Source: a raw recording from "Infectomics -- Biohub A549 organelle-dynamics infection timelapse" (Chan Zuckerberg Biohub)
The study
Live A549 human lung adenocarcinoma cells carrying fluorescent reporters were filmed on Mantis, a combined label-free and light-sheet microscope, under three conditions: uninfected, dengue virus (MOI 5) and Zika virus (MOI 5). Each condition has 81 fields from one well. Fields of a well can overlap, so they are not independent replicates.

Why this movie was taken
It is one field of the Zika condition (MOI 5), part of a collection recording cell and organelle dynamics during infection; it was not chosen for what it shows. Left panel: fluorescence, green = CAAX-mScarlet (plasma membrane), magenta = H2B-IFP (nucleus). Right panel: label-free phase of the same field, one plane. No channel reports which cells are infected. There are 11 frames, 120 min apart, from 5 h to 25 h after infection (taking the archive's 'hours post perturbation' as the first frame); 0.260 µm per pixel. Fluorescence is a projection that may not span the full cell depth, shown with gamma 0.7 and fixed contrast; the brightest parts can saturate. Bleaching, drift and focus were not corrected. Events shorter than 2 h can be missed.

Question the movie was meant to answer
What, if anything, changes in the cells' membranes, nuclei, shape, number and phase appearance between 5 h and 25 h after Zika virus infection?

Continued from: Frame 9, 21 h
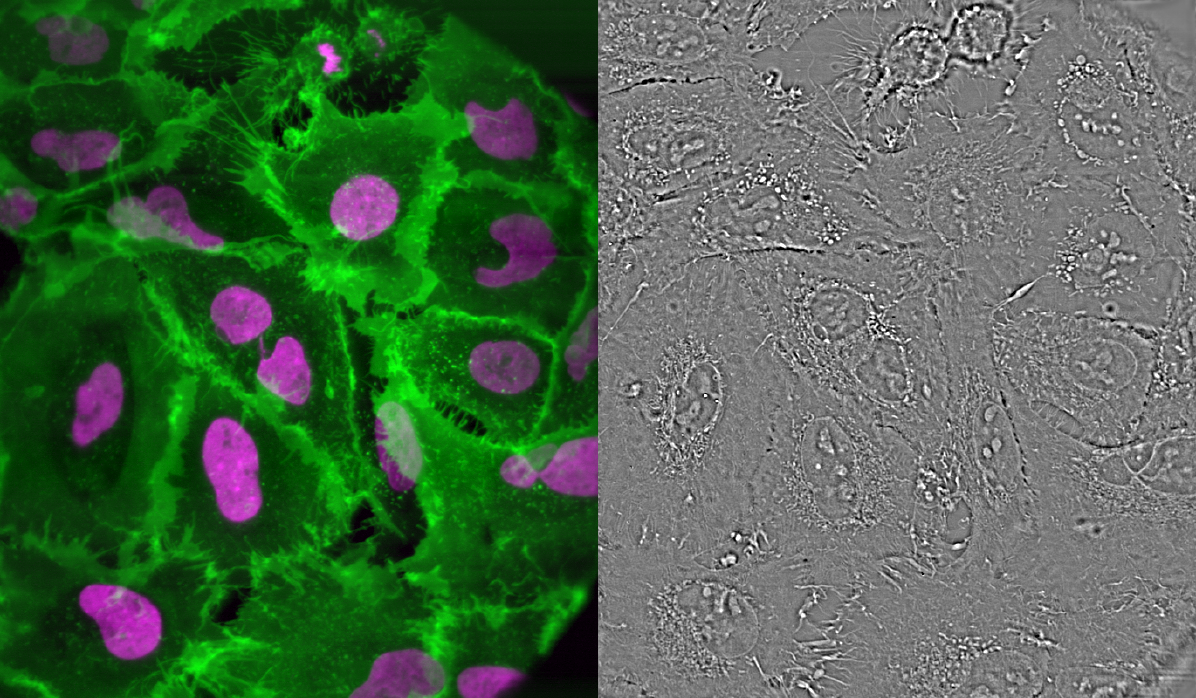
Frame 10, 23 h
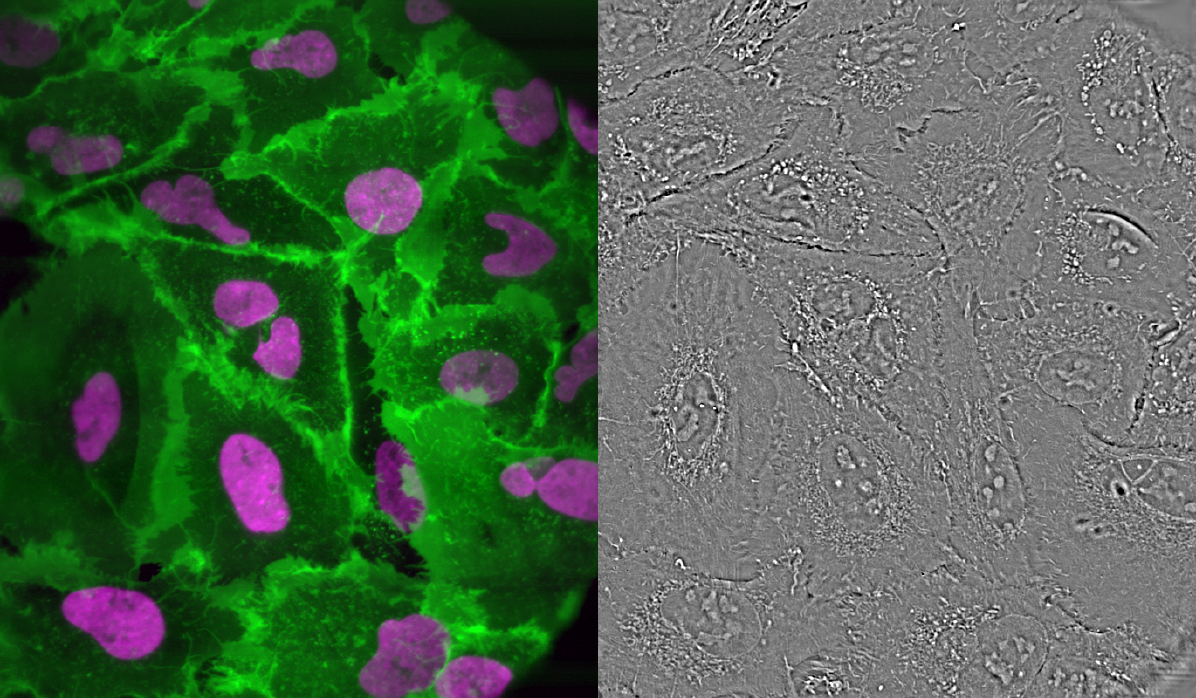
The cell that rounded at the sheet's upper edge has most likely completed division and respread. Both spheres and their retraction fibres are gone, flat cells with decondensed, interphase H2B nuclei now occupy and border that space, and the gap has largely closed. This weakens the death alternative, although the spheres were not followed and a neighbour could have moved in.

The first sisters' bridge may have thinned or broken. Only a faint H2B spike rises from the lower nucleus's notch, and its contact with the upper nucleus is uncertain. Both nuclei lie in one granular, CAAX-outlined territory with no border between them, which favours a binucleate cell. In the second faulty division's product, the round lobe still meets the large nucleus at a narrow H2B neck, and the fainter body stays wedged in the cleft.

One cell has withdrawn its lamella from much of the narrow cell's nucleus while pushing another front across the nucleus of the cell above, so overlap is remodelled locally. The C-shaped nucleus has opened slightly but stays indented, so its cause remains unresolved. Without widespread vacuolation or death, no Zika-specific change is evident.

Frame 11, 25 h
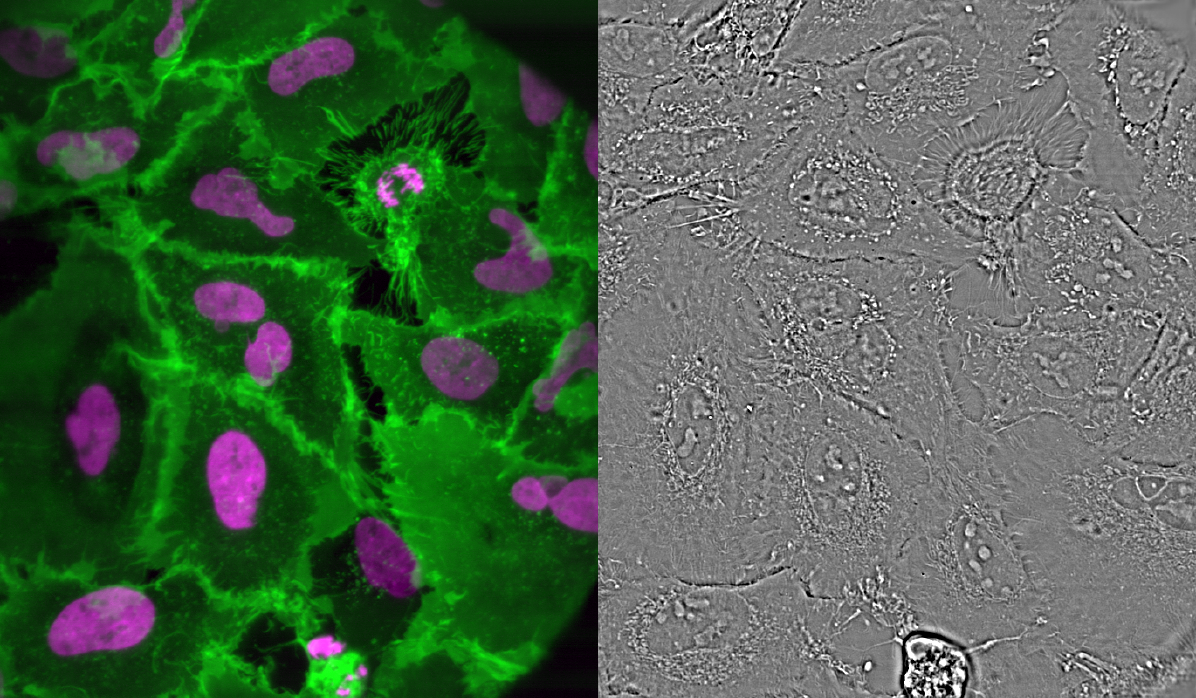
Two cells have rounded up, with apparently opposite fates. Above the centre, the cell with a smooth, round nucleus at 23 h has entered mitosis. Its H2B is condensed into an open, ragged ring, fitting prometaphase or a tilted metaphase plate, and dense retraction fibres hold its former footprint.

At the lower edge, another cell has contracted into a refractile, coarsely granular body. Its H2B is broken into bright, uneven clumps and neighbouring gaps have opened, making this the movie's clearest candidate for death, probably apoptosis. An abnormal mitosis remains possible, and one such cell cannot be attributed to Zika.

The first sisters' H2B strand is no longer visible, leaving a short spike on the lower nucleus and a small body beside the upper one. The bridge has therefore probably broken or thinned below detection. The two nuclei still share one granular territory with no CAAX border between them, so failed abscission and a binucleate cell look more likely than separation, though overlap could hide a border. The second division's large nucleus keeps its necked lobe and the faint body in the cleft, and the C-shaped nucleus stays indented. The narrow cell has broadened into the lower gap. Most cells remain spread, without widespread vacuolation.

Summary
These A549 cells form a motile epithelial sheet. They flatten, trade territory with lamellae, and round on retraction fibres to divide. Mitotic or late-mitotic cells appear at 5, 9, 21 and 25 h, although the 9 h stage was unreadable, so cycling continued throughout. The 5 h cell had divided by 7 h, but its daughters stayed tethered by an H2B bridge that was long at 9–11 h, hidden by nuclear contact at 13–15 h, and seen again at 17–21 h. It faded at 23 h and was undetectable at 25 h; with no CAAX border between the nuclei, a binucleate cell is likely but unproven. The cell rounded at 9 h probably gave two cells with very unequal nuclei, joined by a fine H2B strand at 11 h. From 13 h no border separated them, and the product held a large nucleus, a lobe that became necked by 19 h, and a separate faint H2B body. Lamellae repeatedly opened and closed gaps. Several nuclei folded around 17 h; one smoothed by 19 h, others stayed indented, and one was C-shaped by 21 h. At 25 h one cell contracted with clumped H2B, probably dying.

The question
The movie answers this partly: it shows what changed, but not whether Zika caused it. CAAX-labelled borders were remodelled without general collapse. Visible nuclei, including edge pieces, did not fall (about 16 at 5 h, 20 at 25 h), and three uninfected fields rose similarly. Strongly indented or lobed outlines rose to about half of measurable nuclei, as in two of those three uninfected fields. Phase granularity rose and H2B dimmed in the uninfected fields too, so culture age, crowding or bleaching suffices. One uninfected field even held a chromatin bridge from at least 11 to 21 h, whose nuclei then met in one cell. The one possible contrast is late death: refractile, clumped bodies were seen late in this and two other Zika fields but not clearly in the uninfected ones at 21 and 25 h. That is a few cells in one well per condition, with no infection marker. In other work A549 apoptosis was reported 48 h after high-dose Zika infection (PMC7349056), so a subtle, early or minority effect cannot be excluded.

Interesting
1. The chromatin bridge was seen from 7 to at least 21 h, apart from the hidden interval, despite large movements of both nuclei. I am confident of the bridge, less so of a binucleate outcome. A similar bridge without virus argues against needing a Zika cause. Faster 3D imaging with midbody and nuclear-envelope markers would show the outcome; blinded bridge counts across independent wells would test for a viral link.

2. The second faulty division probably reversed its separation between 11 and 13 h, leaving three nuclear compartments in one cell. The compartments are clear; lineage and shared cytoplasm are moderately certain. Frequent imaging from mitosis, then photoactivating a cytoplasmic marker, would test both.

3. One nucleus curved around granular cytoplasm at 21 h and stayed indented at 25 h. The shape is clear; a viral factory is a guess, and lobed or indented nuclei also occur uninfected. Staining for dsRNA or NS3, ER, centrosomes and lipid droplets would separate the causes, with microtubule perturbation testing the force.

